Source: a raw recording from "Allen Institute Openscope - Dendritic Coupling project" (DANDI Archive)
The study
Awake, head-fixed mice, free to run on a wheel, watch Gabor-patch sequences and natural movies to which they are habituated and whose patterns are violated in later sessions. Two depths of a visual area are imaged at once, to ask whether coupling between apical dendrites and cell bodies depends on how well visual input matches predictions.

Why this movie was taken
It is one of many recordings, an excerpt not chosen for what it shows, and may be uneventful. Female mouse 621603 (Rbp4-Cre;Camk2a-tTA;Ai93, 161 days old), anteromedial visual area. Two-photon GCaMP6f in layer 5 pyramidal neurons; brightening reports calcium rises. Left: nominal depth 20 µm, aimed at apical dendrites. Right: 310 µm, aimed at cell bodies. Contrast is fixed but set separately, with a far narrower intensity range on the left; bright cells can ghost at the same spot in the other panel. Clip 0 to 44.41 s, 160 frames, each averaging 3 raw frames (10.7 Hz); motion-corrected and denoised by the authors. Forward movies: 'worms' 0.7-9.7, 10.7-19.8 and 20.8-29.8 s, 'flower' 30.8-39.8 s, 'worms' from 40.8 s; blank screen between. Mean running speed 0 throughout. Scale not recorded; view may be rotated or mirrored.

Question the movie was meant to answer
Which structures in each plane change brightness, when relative to the movies and blanks, and do the two planes change together?

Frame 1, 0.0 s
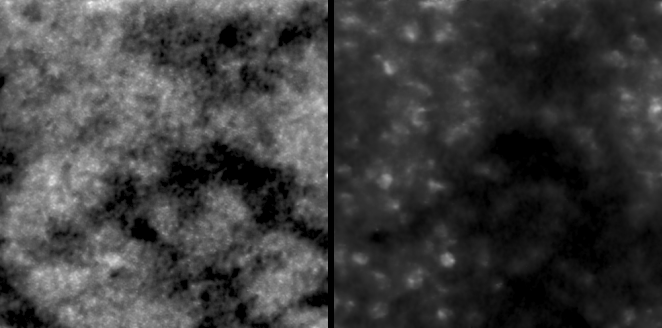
The system is a population of layer 5 pyramidal neurons, the main output cells of cortex, sampled at two levels of the anteromedial visual area. Their cell bodies and basal dendrites integrate largely local and feedforward input, while each apical dendrite climbs to layer 1 and branches into a tuft that receives much of the feedback from other areas. In other work, somatic spikes can propagate back into the tuft, and strong tuft input can trigger dendritic calcium spikes that promote bursting. GCaMP6f reports both as calcium rises, smoothing fast spikes into transients lasting several tenths of a second. The experiment asks how tightly the two compartments are coupled when visual input matches or violates expectation; here the mouse sits still and sees only forward movies.

At this moment the screen is blank, just before the first 'worms' movie. In the deep plane, scattered rounded somata already stand out from dim neuropil, but one frame cannot separate ongoing firing from high resting indicator. The superficial plane is a fine, grainy felt, probably many overlapping tuft branches, with no single dendrite standing out. Dark tracts crossing it are probably pial vessels; the largest roughly overlies a dim deep zone, so cells there may be shadowed rather than silent.

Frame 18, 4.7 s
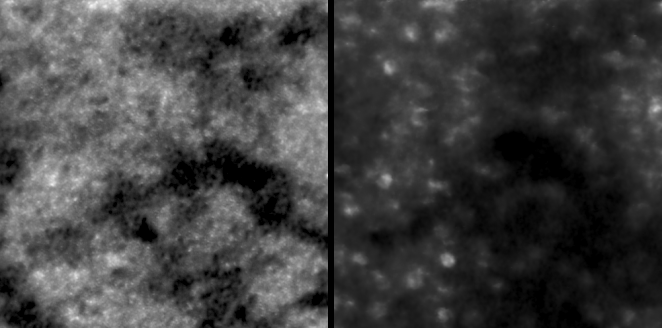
A few layer 5 neurons change their calcium at different times as the first 'worms' movie starts, with no population-wide surge. Among the somata farthest from the large shadowed zone, one brightens by 0.8 s, peaks at 1.1 s, is still bright at 1.7 s and fades by about 3 s. A brighter neighbour peaks near 3.1 s, then partly declines, and a cell at the field edge flickers up at 4.7 s. These are probably brief spike bursts on top of resting fluorescence. The first comes close enough to movie onset to be a visual response, but one presentation cannot exclude spontaneous firing.

The tuft plane shows only very faint partners for these somata, at their exact positions, as crosstalk would give. Its felt is at a low level for about 4 s after the start and has just begun to brighten by 4.7 s, everywhere at once. Neither plane drifts measurably, so a change of depth is not needed to explain this. Coupling between tufts and somata is not demonstrated here, because overlapping branches could hide single-cell events.

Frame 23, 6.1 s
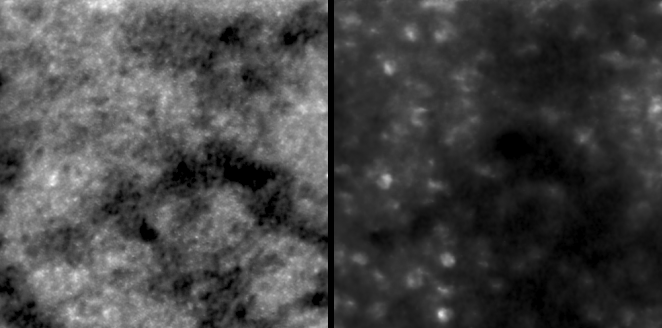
Several layer 5 neurons fire within about half a second midway through the first 'worms' movie. One soma that was dim at 4.7 s rises by 5.3 s, peaks near 5.6 s and is already declining at 6.1 s, a fast-rise, slower-decay shape that fits a short spike burst reported by GCaMP6f. A thin structure beside it peaks at the same time but fades sooner. It may be a dendrite, where a small volume clears calcium faster, or part of another cell. Fainter patches around the dim zone also brighten at 5.3-5.6 s, and another follows at 5.9 s, supporting the idea that cells there are shadowed rather than silent. The near-synchrony could reflect shared visual drive or chance.

In the tuft plane, faint spots appear over the soma and its thin neighbour at 5.6-5.9 s, as ghosts would, and another small spot sharpens by 5.9 s over a steady bright soma. The felt itself brightens gradually across the whole plane, with no jump at the bursts. Calcium in many overlapping branches could do this, but so could a slow optical or baseline change.

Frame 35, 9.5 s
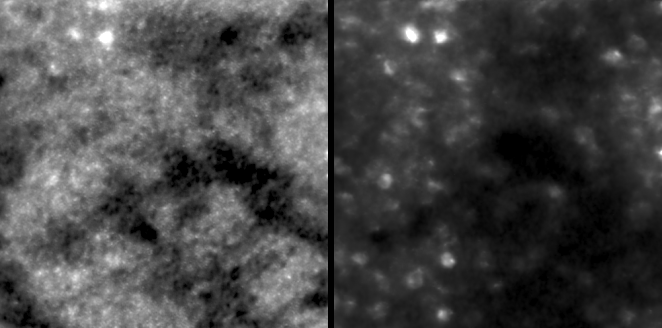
Layer 5 firing becomes briefly concentrated in the last second of the first 'worms' movie, after about two seconds of little new activity. One soma near the shadowed zone peaks around 8.9 s and is already fading at 9.5 s. Another, on the far side of that zone, starts rising by 8.9 s and stays bright. Two neighbouring somata then brighten strongly between 8.9 and 9.5 s, and a cell at the field edge also flares. Such steep rises suggest spike bursts. They precede the movie's end at 9.7 s, so they are not responses to its offset; a shared visual drive is possible but would need to recur in later repeats.

The superficial plane now shows two bright spots exactly over that neighbouring pair, so deep-cell ghosting is the likeliest source. One spot begins near 7 s, more than 2 s before its soma brightens, but this is probably not a dendritic lead. Denoisers of the kind commonly used here predict each frame from past and future ones (PMC10555843), and spots in this dim plane are spread about 2.8 s to either side of their somatic burst. The felt holds its raised level without a jump.

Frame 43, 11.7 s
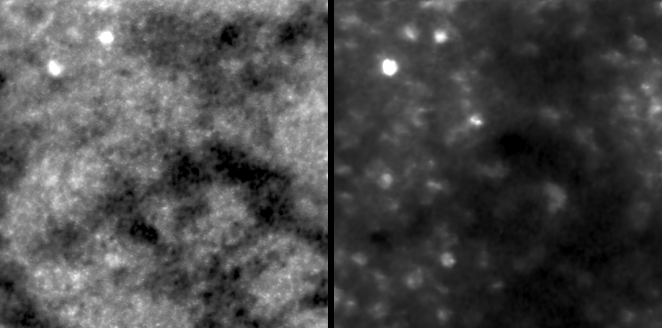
Layer 5 firing subsides across the blank, then resumes in a few cells after the second 'worms' movie begins at 10.7 s. In the neighbouring pair, one soma peaks at 9.5 s and falls below half by 10.6 s. The other reaches its brightest as the first movie ends and decays over about two seconds, probably because a larger calcium load or continued spiking prolongs its signal. New activity in the blank is slight: an edge soma brightens a second time and a cell in the shadowed zone peaks, both at 10.1 s. Another soma near the pair brightens slightly by 11.5 s and flares by 11.7 s, suggesting a spike burst. A small structure bordering the shadowed zone and a diffuse cell across it also rise. These delays, near one second, fit a response to movie content better than to onset, though chance remains possible.

Superficial spots again track somata at matching positions, and the newest shares its soma's shape, favouring ghosting. The dimmer soma of the pair at 9.5 s has the brighter spot, which fits a ghost spread in time, because that soma's burst lasts longer. From about 11 s the whole tuft felt brightens slowly.

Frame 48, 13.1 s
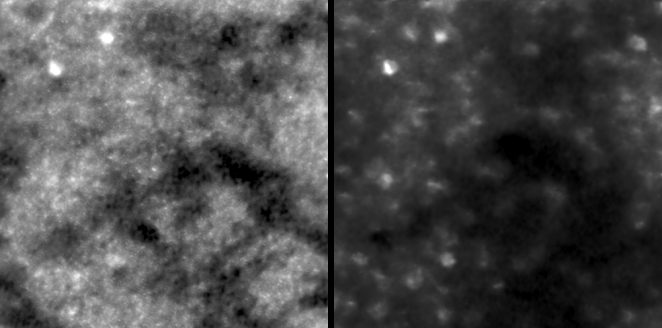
Layer 5 activity passes between a few cells about 1-2.4 s into the second 'worms' movie, without a synchronous burst. The soma that flared at 11.7 s holds its brightness to 12.0 s, then falls sharply by 12.3 s, suggesting its burst has ended. One side stays brighter, so the body may overlap another cell or process.

The small structure bordering the shadowed zone fades mostly within 0.3 s, consistent with fast calcium clearance from a thin process, while the diffuse cell takes about twice as long. Meanwhile, a cell near the field edge beyond the shadowed zone brightens at 12.3-12.6 s and then fades, another on the opposite side flickers up at 12.8 s, and an edge soma climbs gradually to 13.1 s. Such staggered timing could reflect different preferred movie content or spontaneous firing.

The superficial spot matching the flaring soma also narrows to one side, strengthening the ghost interpretation; saturation may hide part of its decline. The surrounding tuft felt keeps brightening slowly and evenly across the plane, along with the diffuse deep background. A shared rise in neuropil calcium is possible, though a common optical or baseline change would look similar.

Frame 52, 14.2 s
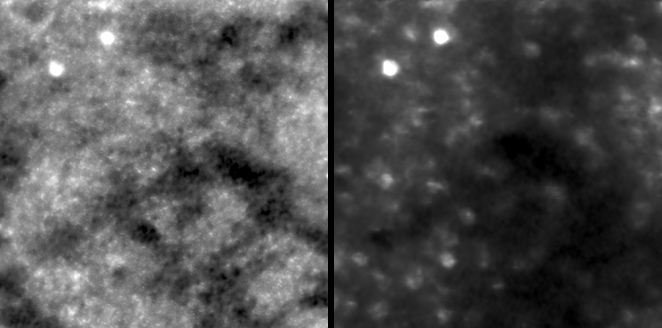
Two nearby layer 5 neurons enter a strong new firing episode 2.7-3.5 s into the second 'worms' movie. The soma that fell after its 11.7 s flare rises again by 13.4 s, dips slightly near 14.0 s and brightens once more at 14.2 s, so it probably fires repeated bursts whose calcium adds to an incompletely cleared load. Its dimmer side fills last; this could be an overlapping cell or an indicator-poor nucleus. Its neighbour climbs from 13.7 s, peaks near 14.0 s and barely declines by 14.2 s, suggesting a burst of several spikes.

The edge soma seen rising at 13.1 s peaks at 13.4 s and fades by 13.7 s, while an elongated process beside it peaks at 13.7 s. At 14.2 s a separate cell close to them starts to flare, and a small soma near the shadowed zone appears. No comparable paired flare was noted at the same point in the first movie, so reliable visual drive is not shown.

The superficial spots grow and round up in step with both somata, favouring ghosting. The tuft felt is now near its brightest so far, after a rise of several seconds that the diffuse deep background shares.

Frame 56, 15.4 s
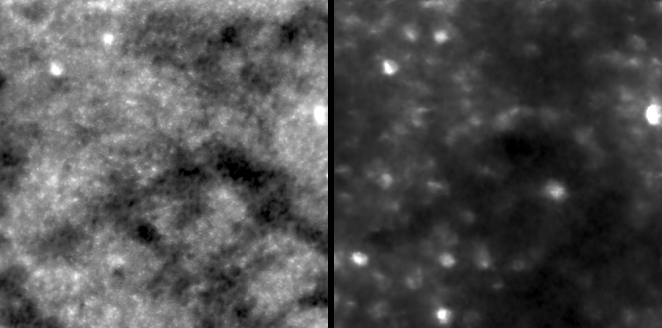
Layer 5 activity passes from one small group of neurons to another, 3.8-4.7 s into the second 'worms' movie. At 14.5 s the small structure bordering the shadowed zone, a cell across that zone, the small soma seen at 14.2 s and the cell near the edge peak together, the last most strongly. All are fading by 14.8 s, fitting brief spiking. By 15.1 s a second group rises, including an edge soma, a soma beside the shadowed zone, a diffuse patch on its border and, away from it, a soma near the field corner; another follows strongly by 15.4 s. Meanwhile the earlier pair decays. That last soma is the one that burst at 5.6 s, also just under 5 s into the movie, hinting at visual drive, but its companions differ.

Superficially, the bright edge soma has a clear spot and the other members of the second group have fainter ones, as ghosts would. In addition, a short streak at the field margin brightens at 14.2-14.8 s with no deep cell beneath it, making it a candidate for real tuft calcium. The felt reaches its peak, shared with the diffuse deep background, which points to more than isolated spots changing.

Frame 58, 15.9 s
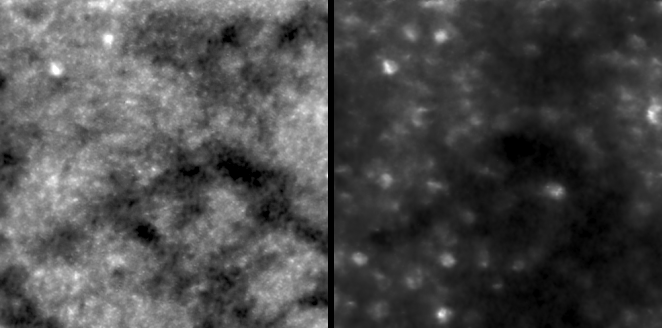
Layer 5 firing is winding down about 5 s into the second 'worms' movie as the second group's calcium transients decay. The very bright edge soma loses more than half of its signal between 15.4 and 15.9 s, and the corner soma falls mostly by 15.6 s. Both suggest that burst firing has stopped and calcium clearance now dominates. The soma beside the shadowed zone dims more slowly, perhaps because of a few continuing spikes. A small cell below that zone brightens weakly at 15.6 s and then fades, but no new strong burst begins.

The edge soma's superficial spot follows the same course, still strong at 15.6 s and about halved by 15.9 s. The bright soma near the opposite edge has a weaker spot that peaks at 15.6 s. Spots that copy each soma's position and decay favour ghosting, with a crosstalk strength that differs from cell to cell. The earlier pair keep clear spots although their somata have dimmed, as expected if denoising spreads these faint signals over neighbouring seconds. The tuft felt starts to dim across the whole plane.

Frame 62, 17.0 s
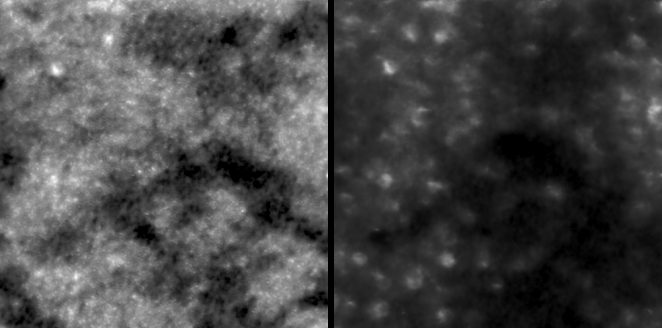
Layer 5 spiking pauses in most of the recently active cells 5.2-6.3 s into the second 'worms' movie, leaving mainly calcium clearance. The soma beside the shadowed zone loses most of its remaining signal by 16.5 s and is faint by 17.0 s, so any late spikes that prolonged its transient have probably ended. Both bright edge somata also dim. One keeps a bright rim around a darker centre, as expected when GCaMP6f fills the cytoplasm but is largely excluded from the nucleus. The one modest new transient is in a cell near the field corner, which peaks at 16.5 s and has mostly cleared by 17.0 s.

The first presentation also had little new activity at about this phase. Shared drive from a less effective stretch of movie is possible, but two quiet periods are weak evidence.

The earlier pair and their superficial spots fade together. That fits ghosting, although coupled dendrites could also decay in step. The tuft felt loses about half of its earlier rise over this second, as the diffuse deep background also sinks, so both planes quieten together on this slow scale.

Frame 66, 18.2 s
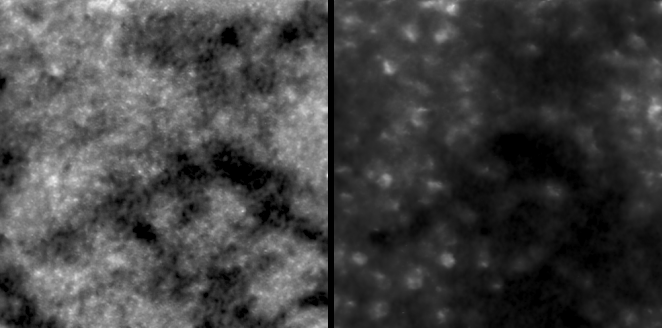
One layer 5 neuron fires a brief burst about 6.9 s into the second 'worms' movie, while most of the network stays quiet. Its soma, at the field margin beyond the earlier active pair, is only faintly bright at 17.3 s, flares by 17.6 s, is clearly falling at 17.9 s and keeps just a modest signal at 18.2 s. That single rise and quick clearance suggest a few closely spaced spikes rather than sustained firing. No matching flare was noted at this phase of the first presentation, so chance firing is as likely as visual drive. A patch beside the bright edge soma rises slightly by 18.2 s, too weakly to call a burst.

The superficial patch over this soma was already present before the burst and brightens only slightly at 17.6-17.9 s, which a ghost spread over several seconds by denoising would do. The earlier pair's superficial spots keep fading for the same reason, so their slow decay should not be read as dendritic clearance. The tuft felt goes on dimming.

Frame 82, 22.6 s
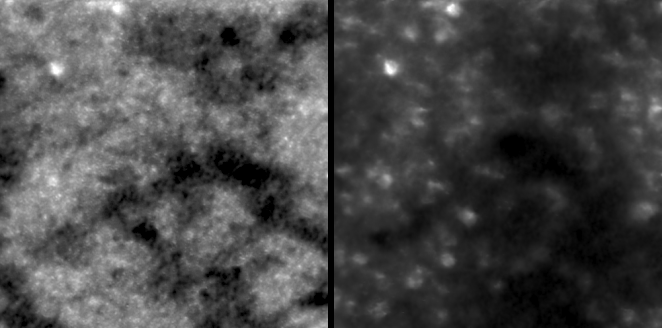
Layer 5 firing stays sparse as the second 'worms' movie gives way to the blank and the third begins. Two somata near the earlier pair flare at 18.7 s and fade by 19.6 s, fitting short bursts, and an edge soma follows at 19.6-19.8 s, just before the movie ends. In the blank, one soma peaks at 20.1 s, and others near and within the shadowed zone brighten weakly by 20.4 s. The timing allows a response to movie offset, but the first blank showed little, so spontaneous firing is as plausible.

About 1.3 s into the third movie, at 22.1 s, a marginal soma and one beside the shadowed zone burst together and are decaying by 22.6 s. Only then does the bright soma of the earlier pair flare, with a diffuse cell near the opposite edge.

The superficial spots over the two brightest somata start to grow 2-3 s before their bursts, the spread that denoising gives to ghosts in this dim plane, so they do not show dendrites leading. The felt reaches a low near 19 s and then brightens slowly again.

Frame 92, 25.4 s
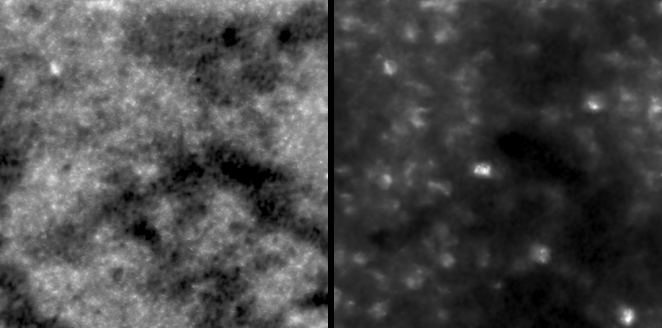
Layer 5 firing passes through three separate small groups 1.8-4.6 s into the third 'worms' movie. The soma rising at 22.6 s peaks at 22.9 s and then declines, while the marginal soma that burst earlier has already faded. A cell far from it peaks near 23.5 s. Two mid-field somata and an edge soma brighten around 24.0 s and have largely cleared by 24.6 s, fitting short bursts.

After a lull, a soma beside the shadowed zone and one near a field corner flare by 25.4 s, with two other cells, one beginning faintly at 24.9 s. This is the phase of the earlier clusters at 5.3-5.6 s and 15.1-15.4 s, but none of these four cells took part in those clusters, and the soma that burst in both of them stays silent now. A shared stretch of movie could recruit different cells each time, yet a chance coincidence of sparse clusters is at least as likely.

The superficial spot tracks the first soma's flare, again as ghosting would, and the late group has faint partners at matching positions. The felt holds an intermediate level.

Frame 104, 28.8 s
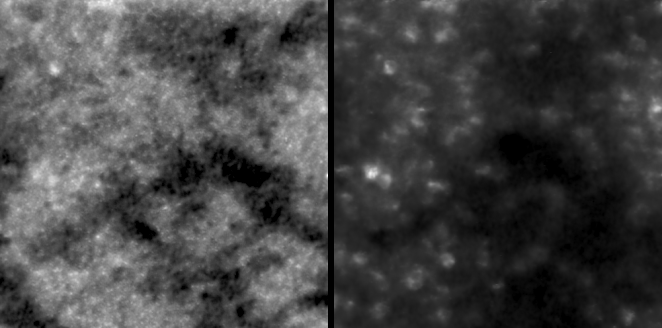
Layer 5 firing winds down after the third mid-movie cluster, pauses, then restarts in one neuron. The soma beside the shadowed zone loses most of its signal by 26.0 s, while a soma beyond that zone stays bright and the corner soma brightens a second time; both drop by 26.5 s, suggesting later or repeated spiking. A small neighbour of the former brightens at 26.5 s and clears by 27.1 s.

Little new activity follows until 28.2 s, a third lull after the cluster. Because the clusters before the three lulls drew on mostly different cells, this adds little to the case for shared visual drive. The burst seen about 6.9 s into the second movie has no counterpart here, so it was more likely spontaneous or unreliable.

By 28.8 s, 8.0 s into the movie, a soma flares beside a steadier neighbour. Flares also occurred around this phase in the earlier presentations, but in other cells.

The corner soma has a faint superficial partner at its exact position, and the new flare only a barely visible one, as weak ghosts would give. The tuft felt shows no jump.

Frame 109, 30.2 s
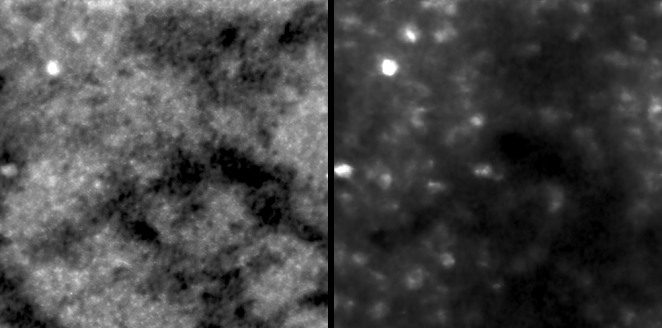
Several layer 5 neurons fire nearly together just after the third 'worms' movie ends, the clearest clustered activity yet seen in a blank. The soma that flared at 28.8 s first loses its signal by 29.3 s, and a short lull follows. At 29.9 s a soma far from the shadowed zone, an edge soma and a cell beside the zone begin to rise. That last cell is the one that flared at 25.4 s. By 30.2 s the first two flare steeply, another soma near the first joins them, and a mid-field soma and the diffuse cell across the zone brighten more modestly. Such jumps suggest spike bursts.

Starting about 0.1 s after the movie's end, this could be an offset response. The earlier blanks showed only weak activity, so spontaneous co-firing is equally plausible. The mid-field soma, earlier described as the small structure on the zone's border, and the diffuse cell also rose together at 11.7 s, hinting at shared input.

The superficial spots match the strongest flaring somata and grow with them, as ghosts would; the tuft felt shows no surge.

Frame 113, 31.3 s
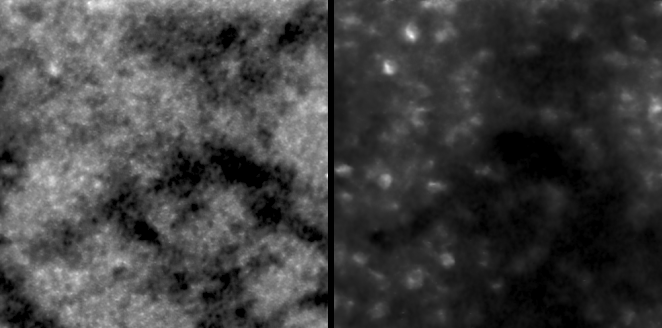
The blank-period burst ends within a few tenths of a second, and layer 5 mostly clears calcium as 'flower' begins at 30.8 s. The cells do not peak together. The soma far from the shadowed zone is already falling at 30.4 s, when its neighbour reaches its brightest and the edge soma is still strong. The mid-field soma and the small border structure are largely down by then, while the diffuse cell across the zone fades by 30.7 s. Brief, slightly staggered spike bursts fit this better than one sustained population event. Both neighbouring somata keep a modest signal at 31.3 s, probably from slow clearance, a few late spikes or high resting fluorescence.

No clear new burst follows the first half second of 'flower', though responses to later content remain possible.

The superficial spots repeat the somatic stagger, one strengthening at 30.4 s as the other weakens, which favours cell-by-cell ghosting, although tightly coupled dendrites would look similar. The tuft felt shows no onset surge.

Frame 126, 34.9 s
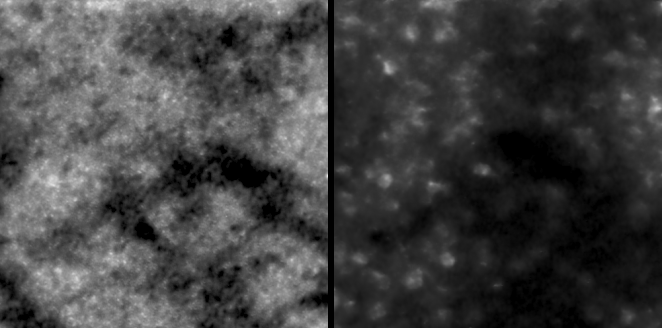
Two widely separated layer 5 neurons burst close together about 1.6 s into 'flower', and then the network goes quiet again. One soma lies on the near side of the shadowed zone and the other in the dim region beyond it. Both are near rest at 31.8 s, flare by 32.4 s and are mostly cleared by 33.0 s, fitting short spike bursts; a small cell at the far side also brightens weakly. Shared drive from the film is possible, but 'flower' has been shown only once. Meanwhile, the blank-period pair lose most of their leftover signal by 31.8 s, suggesting that it was mainly slow clearance.

Little else starts until 34.9 s, when the cell beside the shadowed zone that took part at 25.4 and 29.9 s brightens modestly.

In the tuft plane, the soma beyond the zone gains a matching speck at 32.1-32.4 s, and the nearer soma gains a fainter one. Uneven crosstalk could explain the difference, and a ghost also shows more easily against dark vessel shadow. The felt is at a low around 32 s and then recovers slowly, with no response at the bursts.

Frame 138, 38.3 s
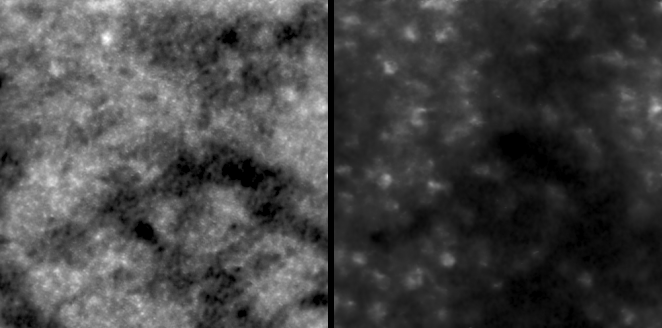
Layer 5 spiking stays sparse 4.1-7.5 s into 'flower'. The cell beside the shadowed zone peaks at 35.2 s, is half cleared by 35.5 s and is back to rest before 36.0 s, fitting a brief burst; a few weaker cells brighten with it. Little else happens until 38.3 s, when a soma beyond the zone brightens modestly and an elongated patch far from it becomes clearer, both too weak to call strong bursts.

The most conspicuous change is superficial: a spot absent at 36.6 s emerges by 37.1 s and keeps growing to 38.3 s, while the soma at its matching position shows no comparable flare, and a second spot sharpens over another soma. Taken alone, this would suggest dendritic calcium without a somatic burst. However, denoising in this dim plane spreads each ghost about 2.8 s to both sides of its source, so an early spot cannot be dated that finely. Vessel outlines follow the brightness of the surrounding felt, and no drift is measurable. The felt itself continues its slow, plane-wide recovery.

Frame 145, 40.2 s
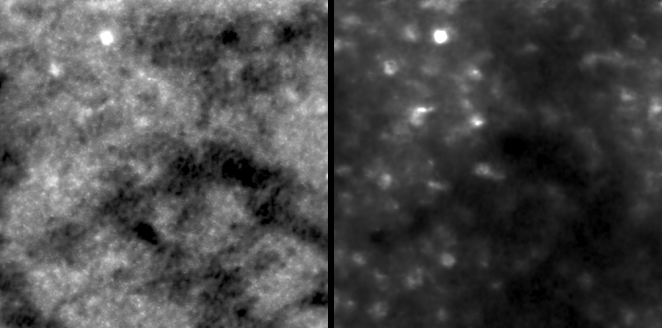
Several layer 5 neurons burst around the end of 'flower', and a small cluster follows in the blank. Two somata beyond the shadowed zone flare at 38.5-38.8 s and largely clear by 39.7 s, fitting brief bursts. Another soma, far from the zone, jumps between 39.1 and 39.7 s, and a mid-field soma on the zone's border rises with it. Both precede the movie's end at 39.8 s, so they are not offset responses. By 39.9 s another mid-field cell and its adjoining process brighten; by 40.2 s they strengthen, the border soma fires again and two nearby cells join. A similar cluster followed the third 'worms' movie, making an offset response possible, although part of this one began too early.

The superficial spots match the strongest flares, and the early growth of one fits a ghost spread in time by denoising. At 39.9-40.2 s, however, a thin beaded process and a short arc also brighten in the tuft plane. Both reach beyond the outlines of the deep cells active next to them, so they could be real tuft dendrites active with the cluster. The felt is slowly rising.

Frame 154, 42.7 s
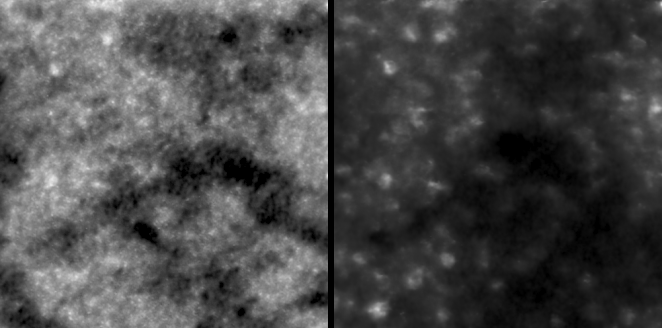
Layer 5 firing peaks around the end of the blank and then dies away early in the fourth 'worms' movie. A soma that showed only a rim at 40.2 s is intensely bright by 40.5-40.8 s, so its burst began before movie onset. It falls from 41.1 s and settles to its rim by 42.5 s. The mid-field border soma peaks with it at 40.5 s, as does an edge soma, while a neighbour of the border soma dips and then peaks at 41.1 s; most have cleared by 41.9 s. Another soma at the field edge bursts later, peaking at 41.6 s. Such staggering suggests separate short bursts. A structure beside the shadowed zone and a cell across it also rise, but they are not the pair seen at 11.7 s, whose diffuse member stays silent here. A corner soma brightens at 42.7 s.

Superficial spots match the strongest flares, favouring ghosting, and some outlast or precede their somata as denoising would make them. The thin superficial process stays bright to about 41.1 s and then fades, again without a deep partner along its far end. The tuft felt shows no onset surge.

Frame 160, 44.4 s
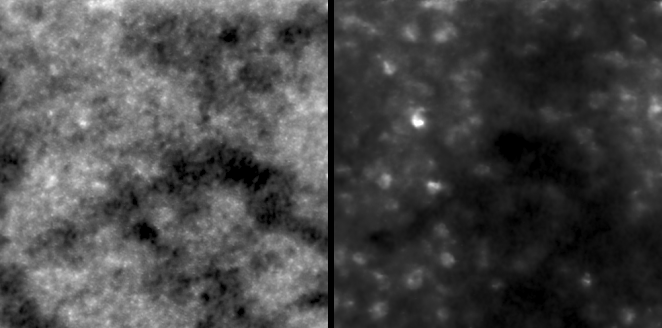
Layer 5 neurons fire another staggered cluster 2.8-3.3 s into the fourth 'worms' movie. The corner soma peaks at 43.0 s and then fades. A mid-field soma flares at 43.6 s and falls by 44.1 s, when a second, farther from the shadowed zone, peaks after starting by 43.9 s; it is already declining at 44.4 s. Beyond the zone, a few cells brighten weakly at 43.9-44.1 s. These are probably short spike bursts. The second soma also burst 3.2 s into the third presentation, and the corner soma 2.7 s into it, so the same cells recur at a similar phase. This hints at visual drive, but neither did so in the first two presentations, and so few repeats could be chance.

Superficial spots match the two strong flares in position and approximate time, and the corner soma has a weaker one, all favouring ghosts. Two other spots fade over somata that change little, which fits the tail that denoising leaves after their earlier bursts.

Through the clip's end, somata burst sparsely while the tuft felt rose and fell only slowly, in rough parallel with the deep background. Fast tuft-soma coupling remains unproven.

